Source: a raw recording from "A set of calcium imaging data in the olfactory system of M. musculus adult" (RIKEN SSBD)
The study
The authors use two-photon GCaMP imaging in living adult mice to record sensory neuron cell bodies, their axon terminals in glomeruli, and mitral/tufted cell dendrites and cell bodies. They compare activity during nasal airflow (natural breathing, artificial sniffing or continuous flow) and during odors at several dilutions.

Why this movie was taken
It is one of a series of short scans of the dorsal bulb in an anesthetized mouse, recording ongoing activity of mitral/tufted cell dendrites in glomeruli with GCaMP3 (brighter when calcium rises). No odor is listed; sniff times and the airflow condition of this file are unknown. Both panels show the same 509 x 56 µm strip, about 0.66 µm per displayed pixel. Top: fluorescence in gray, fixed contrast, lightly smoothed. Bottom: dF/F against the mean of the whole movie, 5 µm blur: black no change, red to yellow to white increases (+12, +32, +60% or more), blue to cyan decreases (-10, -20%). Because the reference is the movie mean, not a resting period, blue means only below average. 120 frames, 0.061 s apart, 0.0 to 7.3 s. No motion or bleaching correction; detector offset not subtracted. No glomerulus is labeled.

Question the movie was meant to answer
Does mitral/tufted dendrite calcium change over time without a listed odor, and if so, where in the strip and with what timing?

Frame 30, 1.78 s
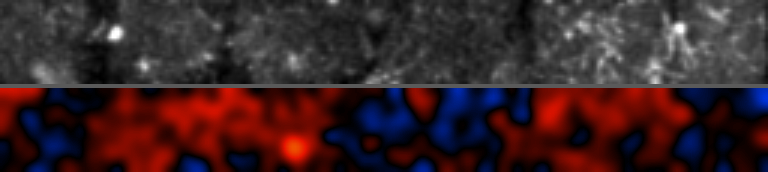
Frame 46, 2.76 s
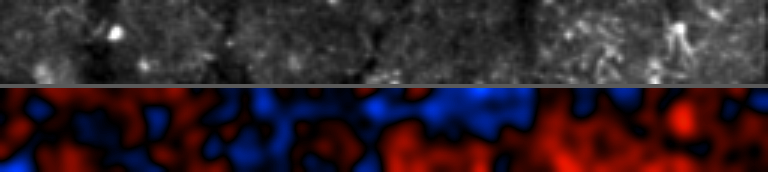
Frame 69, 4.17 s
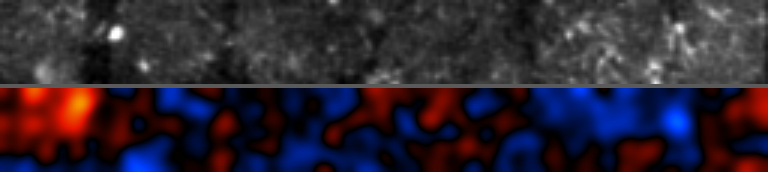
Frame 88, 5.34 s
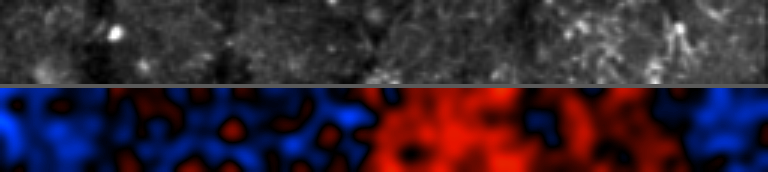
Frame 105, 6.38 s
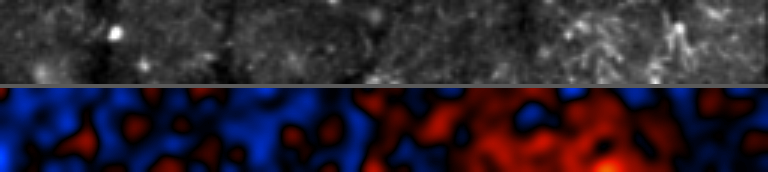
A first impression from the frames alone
The rhythm turns over within single frames: one long edge changes before the other, as a raster scan crossing a fast, nearly synchronous calcium pulse would show. Seen: at the start of several pulses (1.66, 2.76, 3.13, 6.01, 7.05 s) dendrites along one long edge (bottom of the strip) are already above average while those along the opposite edge are at or below it. When pulses fade (2.27, 6.26 s) the same edge goes low first. The close-up kymograph bands also tend to begin and end earlier at that edge. At 2.76 s the split runs across mid-strip and filaments together. At 6.01 s mid-strip is raised over nearly its full depth, but the filaments only over about half. Inference: if the slow scan axis runs across the strip, the early-looking edge is just sampled later in the frame. The pulse onset would then be faster than the 61 ms frame, and the line position where it turns on would give sub-frame timing. Partial filling of the filaments at 6.01 s then independently supports mid-strip leading by tens of milliseconds. The alternative is a real wave across the glomeruli, or a breathing tilt about the long axis. The notes do not consider scan timing, which affects every phase lag of tens of milliseconds they quote.

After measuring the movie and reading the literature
Apparent edge-first wave fits line-by-line scan timing
A rhythmic calcium pulse seems to start at one edge of the strip, most likely because the microscope draws each picture line by line; the same skew appears in 14 of 15 tested patches across four recordings, although the scan direction itself could not be checked.

In this anesthetized mouse, dendrites of the bulb's output neurons in part of the strip brighten about 2.8 times a second, a rate compatible with breathing, though no breathing trace exists. The first reader saw pulses begin and end earlier along the lower edge and suspected the scan.

The decisive checks, scan direction and a reversed scan, cannot be made: the record lacks them. What follows shows a skew; its cause is inferred.

The skew is seen clearly. In the filaments the lower half is ahead in 30 of 30 rising frames and behind in 27 of 30 falling frames; mid-strip is weaker (24 and 21 of 30), and the weakly rhythmic columns 38-72 show nothing by this count (18 and 13). Delay grows by 1.78 ms per row in filaments and 1.33 in mid-strip; smoothing alone produces none.

A scan should act alike on all tissue. The bottom leads in 14 of 15 territories from four movies, the exception being uninformative. A common skew of 1.8 ms per row, below the 2.19 the frame time allows, accounts for 14 of 15 slopes. Shifting rows by that amount reduces the top-bottom difference more than no shift or the opposite shift in 15 of 15. The bottom of one frame matches the top of the next better than its own top in 13 of 15 with narrow edges, but only 9 of 15 with wide ones. Breathing motion in the plane is tiny and a static cell hardly modulates; axial motion was not measured.

Some results pull the other way. Slopes range from about 1 to 2.5 ms per row beyond time-bootstrap error, some exceed the ceiling, one territory falls outside the common-skew simulation, and halves of mid-strip disagree. A test at other frequencies was inconclusive. Small tissue gradients may therefore exist.

Two additions by the first reader do not hold as stated. Whole-waveform phase in matched rows puts mid-strip 13 ms ahead of filaments (11-17), and cross-correlation gives 16 ms, but pulse onsets lead in only 10 of 18 pulses, median 4 ms, over 20 ms in 3. Partial filling at 6.01 s is thus no secure evidence of an onset lead of tens of milliseconds. Per-pulse 20-80% rise is 55 ms in filaments (under one frame in 14 of 18) but 71 ms in mid-strip, so onset is about as fast as a frame.

The warning is sound: unmatched rows change the apparent lead from -18 to +42 ms. Sequential raster sampling is standard (PMC7043026). The source paper could not be opened. This is a timing correction for the dataset, not new biology.

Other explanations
Real wave across glomeruli, bottom first. For: a delay exists in the pixels, and slopes are not perfectly uniform. Against: same sign in 14/15 territories of four unrelated fields, rates clustered around a value allowed by the frame time, and continuity into the next frame. Horizontal slopes are 0.05-0.18 ms/column in the two main territories, mixed up to +/-1.2 elsewhere. A bottom-first wave with the same speed in every field would pass the image tests; only scan reversal separates it. About 5% as main cause.

Breathing tilt or motion. For: motion at the rhythm exists and is larger along x than y. Against: 0.037 native pixel along x and 0.005 along y; a bright static cell and the left dark gap modulate by 0.6-0.7% against 9.5% in filaments. Axial motion was not measured. About 1-2%.

Noise or selected frames. Against: all-frame counts and row shuffling in the main territories. Under 1% for filaments.

Projection, averaging or excerpting. The strip is a single plane, not a projection, with no missing or repeated frame found. Smoothing gives 0.01 ms/row when no delay is present. The movie-mean reference adds the same baseline to each row at all times and cannot make a lag. Under 1%.

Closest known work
Nearest opened: PMC7043026 (passages). Same: states that raster scanning samples all pixels sequentially, the mechanism inferred here. Differs: aims at signal-to-noise; the passages read do not describe a skewed synchronous pulse.

PMC7378796 (passages opened). Same: sniff-locked GCaMP6f signals without odor in anesthetized mouse bulb, with timing differences. Differs: resonant scanning, whole-region averages, no row skew in the passages read.

PMC6201912 (abstract only) and PMC13289718 (abstract only): within-frame or rolling-shutter distortion from motion; same sequential-row principle, but motion rather than fluorescence timing.

What is left as new: only a measured skew, about 1.8 ms per 2 um row, for this dataset.

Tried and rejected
Slow (0.5-1.9 Hz) and fast (3.5-5.5 Hz) bands as a fixed-lag test: 10 of 12 positive and significant or not in mixed fashion was not claimed, because many intervals span zero; other3 38-72 is opposite in the slow band (-2.88, CI -6.0 to -1.51) and other3 135-190 slightly negative in the fast band (-0.27). So a frequency-independent lag was not proven.

My first selection of 12 territories left out three weak ones; a check restores them (14/15 rather than 12/12). Main 38-72 has erratic row phases and no continuity difference (0.17, 0.17, 0.18).

Gap columns 172-176 as a quiet control: rejected, it modulates by 7.6%.

Mid-strip lead by pulse onset: not reproduced.

Searches for line-timing correction in calcium imaging gave no direct description.

